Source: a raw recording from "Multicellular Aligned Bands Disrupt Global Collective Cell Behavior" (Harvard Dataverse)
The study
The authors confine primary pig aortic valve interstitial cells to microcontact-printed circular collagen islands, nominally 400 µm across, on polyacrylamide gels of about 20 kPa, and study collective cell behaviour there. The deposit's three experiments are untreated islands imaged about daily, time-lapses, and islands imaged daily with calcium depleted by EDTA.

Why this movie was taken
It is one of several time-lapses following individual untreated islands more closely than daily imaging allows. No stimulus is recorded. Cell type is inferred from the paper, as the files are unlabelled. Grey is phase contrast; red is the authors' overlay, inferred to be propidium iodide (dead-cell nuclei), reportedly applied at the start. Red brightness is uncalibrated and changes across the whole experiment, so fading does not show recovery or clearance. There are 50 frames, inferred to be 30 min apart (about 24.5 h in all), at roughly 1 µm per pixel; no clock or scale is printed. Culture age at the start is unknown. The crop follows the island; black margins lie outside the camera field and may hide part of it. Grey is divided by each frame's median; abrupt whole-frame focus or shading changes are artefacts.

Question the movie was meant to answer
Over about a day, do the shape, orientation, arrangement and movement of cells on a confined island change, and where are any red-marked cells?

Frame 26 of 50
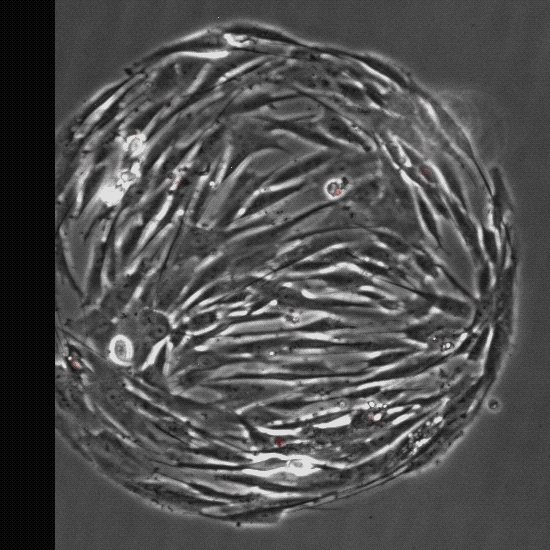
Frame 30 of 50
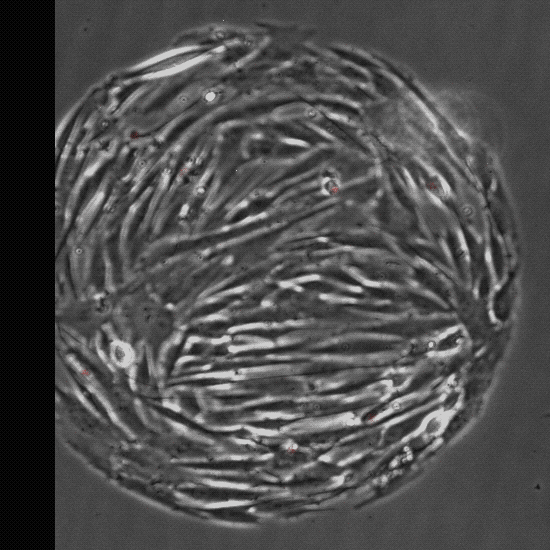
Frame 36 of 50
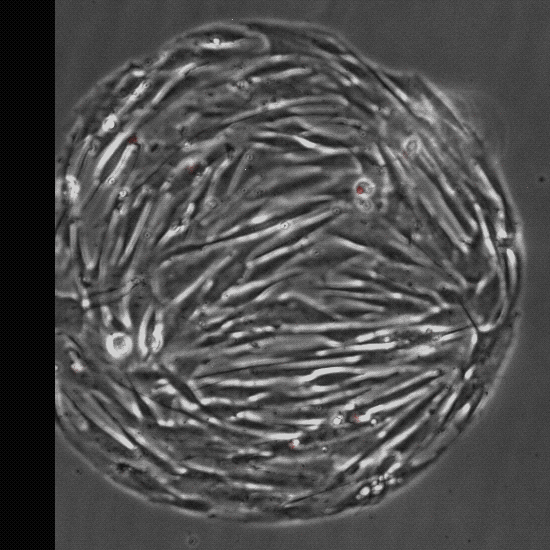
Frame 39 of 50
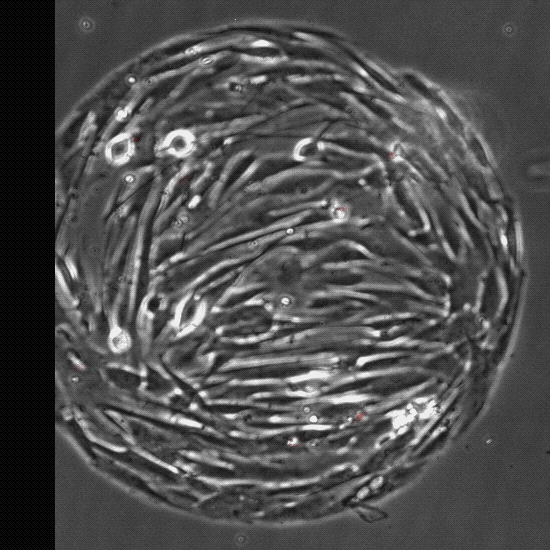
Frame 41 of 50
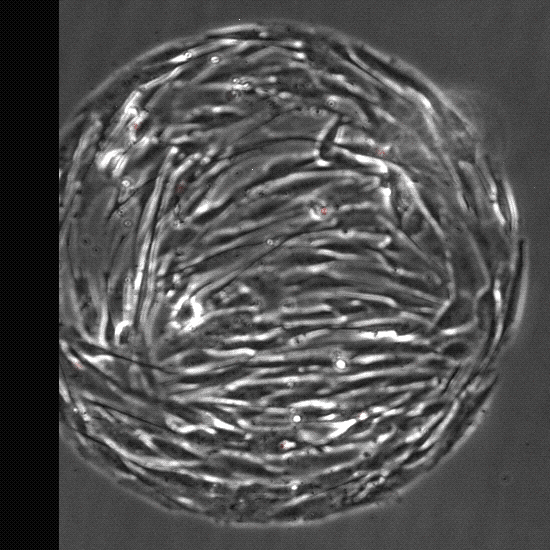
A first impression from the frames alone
Thin, straight dark lines cross the cell files at an angle, suggesting a second layer or fibres at the defect. In frames 30-34, and again in 36-41, long narrow dark lines run obliquely across steep and transverse cells instead of following them. Some last for several steps in about the same place. They could be thin cells or processes crossing above or below the monolayer, matrix fibres, or wrinkles of the soft gel under traction. In other spindle-cell layers, +1/2 defects can accumulate cells and seed layering, so crossed layers here would be an early sign of three-dimensional organisation. My earlier notes treat the island as one layer.

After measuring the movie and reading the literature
A few cell tails cross neighbouring valve cells
On this island two thin dark lines that cross rows of valve cells could be followed and both look like tapered ends of single spindle cells overlapping their neighbours in the image; how common such crossings are, and whether they start a second layer, is not shown.

What cannot be tested comes first. One phase-contrast plane gives no height, so whether these cells form two layers, and which lies above, is unknown. The source paper could not be opened.

Two lines at the lower left of this island were followed. Line A belongs to a broad dark spindle in frames 28-32; from 33 a thin tail runs across two steep bright cells. Line B leaves a nucleus-sized swelling at frame 40, crosses steep cells through 42, and is gone by 43. They are about 4 px wide and continuous over bright and dim background. Of 863-882 random segments per frame, none matched at three of the four profiles and 0.12% at the fourth, on continuity, straightness, depth and background range together. The lines were picked by eye, so this shows that they stand out, not how many there are.

Each looks like the tapered end of a single cell, not a fibre or wrinkle: 2 of 2 reach a cell-like body and change within hours. One event each in 6-2 and 11-2 agrees. There a spindle lying across its neighbours rounds up, and in 11-2 two bright bodies then sit on the same thin line, probably a division along retained processes, which is known behaviour (PMC7614879). In 7-1 nothing was followed.

Several measurements went against a wider reading. Of 18 random detector hits, at most one is a thin process and none clearly crosses a bright cell. Bright ridges are detected as often as dark. The hits cluster near +1/2 defects (41 of 142), but so do bright ones (45 of 157), as expected where direction turns sharply. Lines are deeper over bright cells, but random segments are too. I therefore claim no frequency, no time trend and no link to defects.

The display did produce one feature. The apparent start at frame 26 is a refocus and crop jump, shared by 7-1. In the better-focused 6-2 and 11-2 the followed events fall in the first half. The projection of all depths onto one plane could also make cells that merely adjoin look crossed, though A and B continue across other cells. Images 30 min apart leave identity between frames a judgement.

The nearest known work, PMC10019763, describes whole crossed layers in myoblasts at stationary defects. Four followed single-cell overlaps in valve cells on soft islands are a small case of the same kind. A z-stack of nuclei and membranes would decide whether any of them is a second layer.

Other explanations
1. Early crisscross second layer at a +1/2 defect. Seen for: 41 of 142 dark crossing hits (29%) lie within 50 px of a detected +1/2 defect, about 10% of the area. Against: so do 45 of 157 bright hits, and the hits are mostly not real lines; no sheet or lasting patch of crossing cells seen. No height data. 0.07.
2. Cell process running in a gap or a border seen end to end, without overlap. For: most detector hits are borders. Against for A and B: they continue across bright cells. 0.1 for A and B; likely for most fainter lines.
3. Collagen fibre or gel wrinkle. Against: body-like swelling, movement, loss within hours. 0.03 for A and B; untested for others (no collagen label or beads).
4. Retraction fibres of dividing cells. Fits 11-2 frames 21-22; no division was linked to A or B.
5. Focus artefact. Explains the apparent start at 26, not the lines themselves, which persist over several frames at steady focus.

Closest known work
PMC10019763 (Crisscross multilayering of cell sheets; passages read) is nearest. Same: elongated cells of crossed direction overlap where oriented domains meet, in phase contrast. Differs: unconfined myoblasts and RPE1 cells, collective layers at stationary +1/2 defects; here only single tails in valve cells. It credits Elsdale and Foley 1969 (PMC2107743) with crisscross layering in lung fibroblasts; I could not open that paper.
PMC7614879 (passages read): mitotic cells keep retraction fibres that guide daughters; fits the 11-2 event; differs, MCF10A cells.
PMC7619237 (passages read): elongated cells may keep their shape through mitosis; differs, ours round up.
Left as new: only the cell type and the soft confined island, in 4 followed cases.

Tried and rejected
Line detector version 1: too permissive. Version 2: finds planted lines but equally many bright ridges, and at most 1 of 18 random hits is a thin process, so its counts, the rise at frame 26 and the clustering near defects are not used as evidence. Depth greater on bright background: rejected as separate evidence, since random segments show it. Ridge tracking by column minima jumps between cells. A check stopped before finishing 7-1; selected frames were done in a check.

